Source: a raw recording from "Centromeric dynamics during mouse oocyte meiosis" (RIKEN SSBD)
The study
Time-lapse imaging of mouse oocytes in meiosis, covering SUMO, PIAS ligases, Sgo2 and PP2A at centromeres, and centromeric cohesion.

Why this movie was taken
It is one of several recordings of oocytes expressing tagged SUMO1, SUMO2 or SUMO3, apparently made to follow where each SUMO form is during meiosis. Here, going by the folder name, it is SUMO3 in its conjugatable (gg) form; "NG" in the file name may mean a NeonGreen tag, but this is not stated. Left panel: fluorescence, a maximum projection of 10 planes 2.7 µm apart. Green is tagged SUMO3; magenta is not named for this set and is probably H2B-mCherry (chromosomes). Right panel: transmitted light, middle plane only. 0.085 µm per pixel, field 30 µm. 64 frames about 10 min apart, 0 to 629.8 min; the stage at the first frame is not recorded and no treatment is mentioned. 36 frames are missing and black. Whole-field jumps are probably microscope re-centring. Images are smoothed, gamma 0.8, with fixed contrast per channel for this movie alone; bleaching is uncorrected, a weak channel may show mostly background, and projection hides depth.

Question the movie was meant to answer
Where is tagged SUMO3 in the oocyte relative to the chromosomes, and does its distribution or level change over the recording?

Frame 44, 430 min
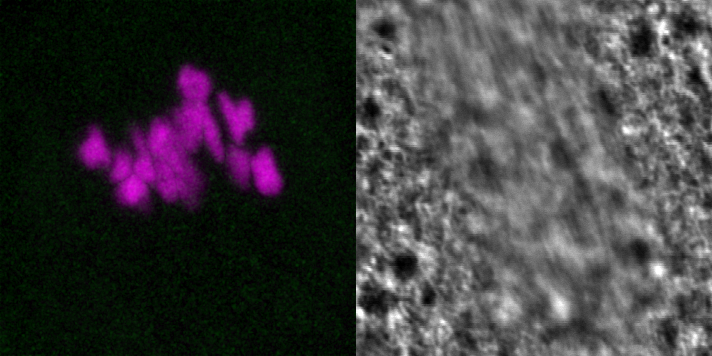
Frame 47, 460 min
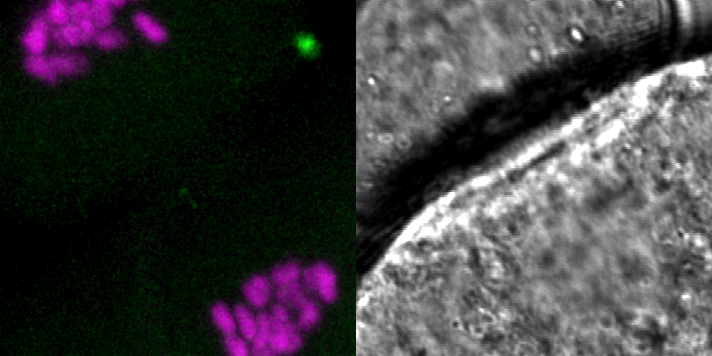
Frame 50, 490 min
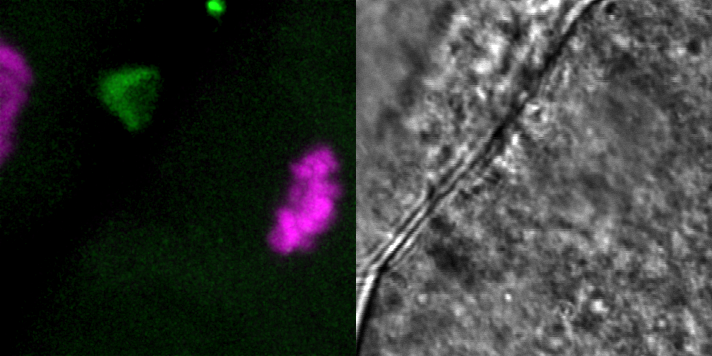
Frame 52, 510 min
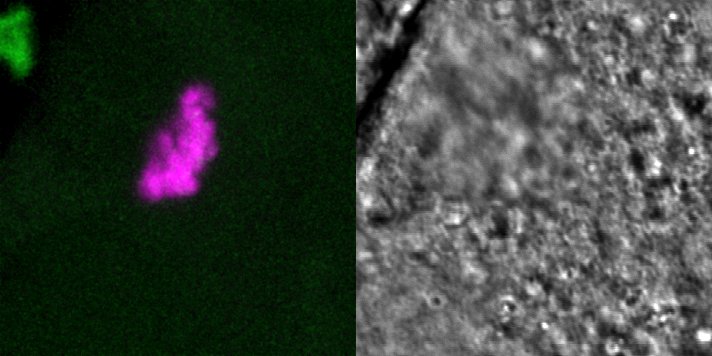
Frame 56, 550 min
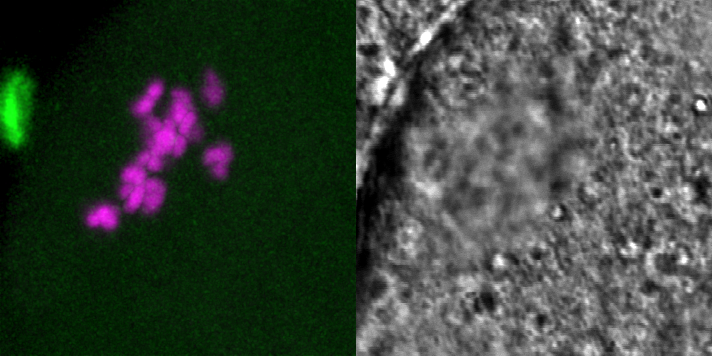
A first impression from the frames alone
SUMO3 returns to the chromosomes only between the two divisions. Seen: bivalents lack clear SUMO3 enrichment from 110 to 460 min. The oocyte's chromosome mass carries a weak but clear SUMO3 signal at 490-540 min and has almost lost it by 550 min as the chromosomes come apart. Bright meiosis I bivalents lack the signal, which argues against spill-over. Known: Cdk1 activity dips between the meiotic divisions without an interphase nucleus forming. Inference: low Cdk1 or phosphatase activity briefly favours SUMO conjugation on chromatin, and recovery of Cdk1 reverses it. Tight packing could also make a weak coat easier to detect.

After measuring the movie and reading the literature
SUMO3 gathers on oocyte chromosomes after meiosis I
In all three dividing mouse oocytes examined, the small protein tag SUMO3 became stronger on the chromosomes around the end of the first division and weaker afterwards, returning to its earlier level in only one of them; this is probably what the source study reports.

First, what could not be tested: no conjugation-dead SUMO, single planes, centromere marker or Cdk1 manipulation was available, so conjugation, centromeric position and cause are all inferred.

After the first division the chromosomes left in this oocyte carry a weak but real SUMO3 signal. In L19 green on meiosis I bivalents is within about two null deviations of background in nearly all measurements. It is 33% over its surroundings at 510 min (7.7 sd), 17-18% at 530-540 min, 7% at 550 min and 1-2% by 610-630 min. The 490 min frame shows 36% but only 1.4 sd, because midbody and uneven cytoplasm widen the null; its green-red correlation of 0.60 supports a real signal. Packing does not explain it: per unit chromatin, green rises 8-fold while chromatin brightness rises 1.35-fold. The same projection and smoothing apply to the null, but depth effects cannot be fully excluded.

A post-anaphase rise is seen in 3 of 3 dividing SUMO3 oocytes and 1 of 1 SUMO2 oocyte. The rest of the claim is narrower. Return to the meiosis I level is clear only in L19, 1 of 3. In L25 much of the percentage fall comes from brighter cytoplasm: the coat per chromatin drops about 2.3-fold and stays about six times its meiosis I value. L22 is still at 19% in frame 63. L22 and L25 bivalents have a faint coat throughout. L22 rises to 34-39% just before anaphase, then shows 1% on its oocyte set in early anaphase before 78-87% at telophase; I cannot explain that dip. SUMO3 is also on chromatin just after nuclear envelope breakdown, so 'only between the divisions' fails. The SUMO1 movie shows no coat but is too uneven and sparsely sampled to count as a negative.

The Cdk1 dip is untested. L22's early onset and L23, which never divides yet gains SUMO3 on bivalents, partly while its cytoplasm dims, argue against it as the only trigger.

This is probably the starting observation of the source paper. The record names none; topic and figure label match Ding et al. 2018, whose title names a post-anaphase SUMO pathway. I saw its citation in PMC12436617 but could not read it. The nearest study opened, PMC11496499, reports endogenous SUMO-2/3 on chromosomes at anaphase I but also at both metaphases, which partly conflicts with the tagged protein here.

The finding is real and very likely already published. What may remain is SUMO3 build-up without division, in one possibly abnormal oocyte.

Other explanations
1. Packing makes a weak coat visible: about 7%. For: L19 signal is best when the mass is compact and fades as it loosens. Against: in L19 green per chromatin rises 8-fold while chromatin brightness rises 1.35-fold; loosely arranged L25 anaphase chromosomes carry it. 2. Magenta bleed-through: under 3%. Against: L19 bivalents nearly as bright lack it, and L22 patches differ from the chromatin pattern. For: correlation with red reaches 0.75 in L22 at telophase. 3. Growing pool of tagged SUMO: may help detection and explain part of the residual coat in L22 and L25; cannot explain L19's loss at metaphase II as the pool keeps growing, nor L23's rise at frames 18-53 while background falls 9.9 to 3.7. 4. Non-covalent binding or trapping of free SUMO: about 15%, not testable here. 5. Chromosome dispersal lowers the measured coat afterwards: small, since the per-chromatin ratio also falls in L19.

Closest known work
Nearest that I opened: PMC11496499 (passages), endogenous SUMO-2/3 in fixed mouse oocytes, on chromosomes at pre-MI, MI, anaphase I and MII. Same: SUMO2/3 on anaphase I chromosomes. Differs, and partly conflicts: here tagged SUMO3 is faint or absent at metaphase I and faint or reduced at metaphase II. Nearest in subject, not opened (no PMC id found): Ding et al. 2018, probably the source of these movies. PMC12436617 (passages opened) says SUMO and PIAS are needed to keep pericentromeric cohesin after anaphase I, targets unknown, and that Cdk1 activity may fall only partly between divisions; no SUMO imaging in those passages. PMC4268692 (passages): worm embryo mitosis, chromatin SUMO rises in metaphase and falls in anaphase, opposite timing. PMC6679583 (passages): SUMO in worm oocyte meiosis I. PMC10172491 (passages): centromere SUMO review, this timing not found. Left as possibly new: only the L23 rise without division, n = 1.

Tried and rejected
Raw displayed differences were replaced by gamma-removed values with shifted masks and per-chromatin ratios. A check takes the largest chromosome group, which in L25 frames 49-50 is the presumed polar body; L25 oocyte values are therefore from a check. SUMO1 as a negative control was rejected: steep background (ring sd 5-11), wide frame gaps, no frame surely at peak telophase, and displayed differences of 6.1 and 11.8 at frames 50 and 62 that disappear or shrink with local rings and blob masking (-0.4 and 2.4). Could the projection or processing produce it? A maximum projection does not add overlapping chromosomes, and the null masks pass through the same projection, smoothing and contrast, so unlikely; but a plane-specific bright patch or a depth change of the spindle cannot be excluded without planes. Black level is unknown, so percentages are approximate and not comparable between movies.

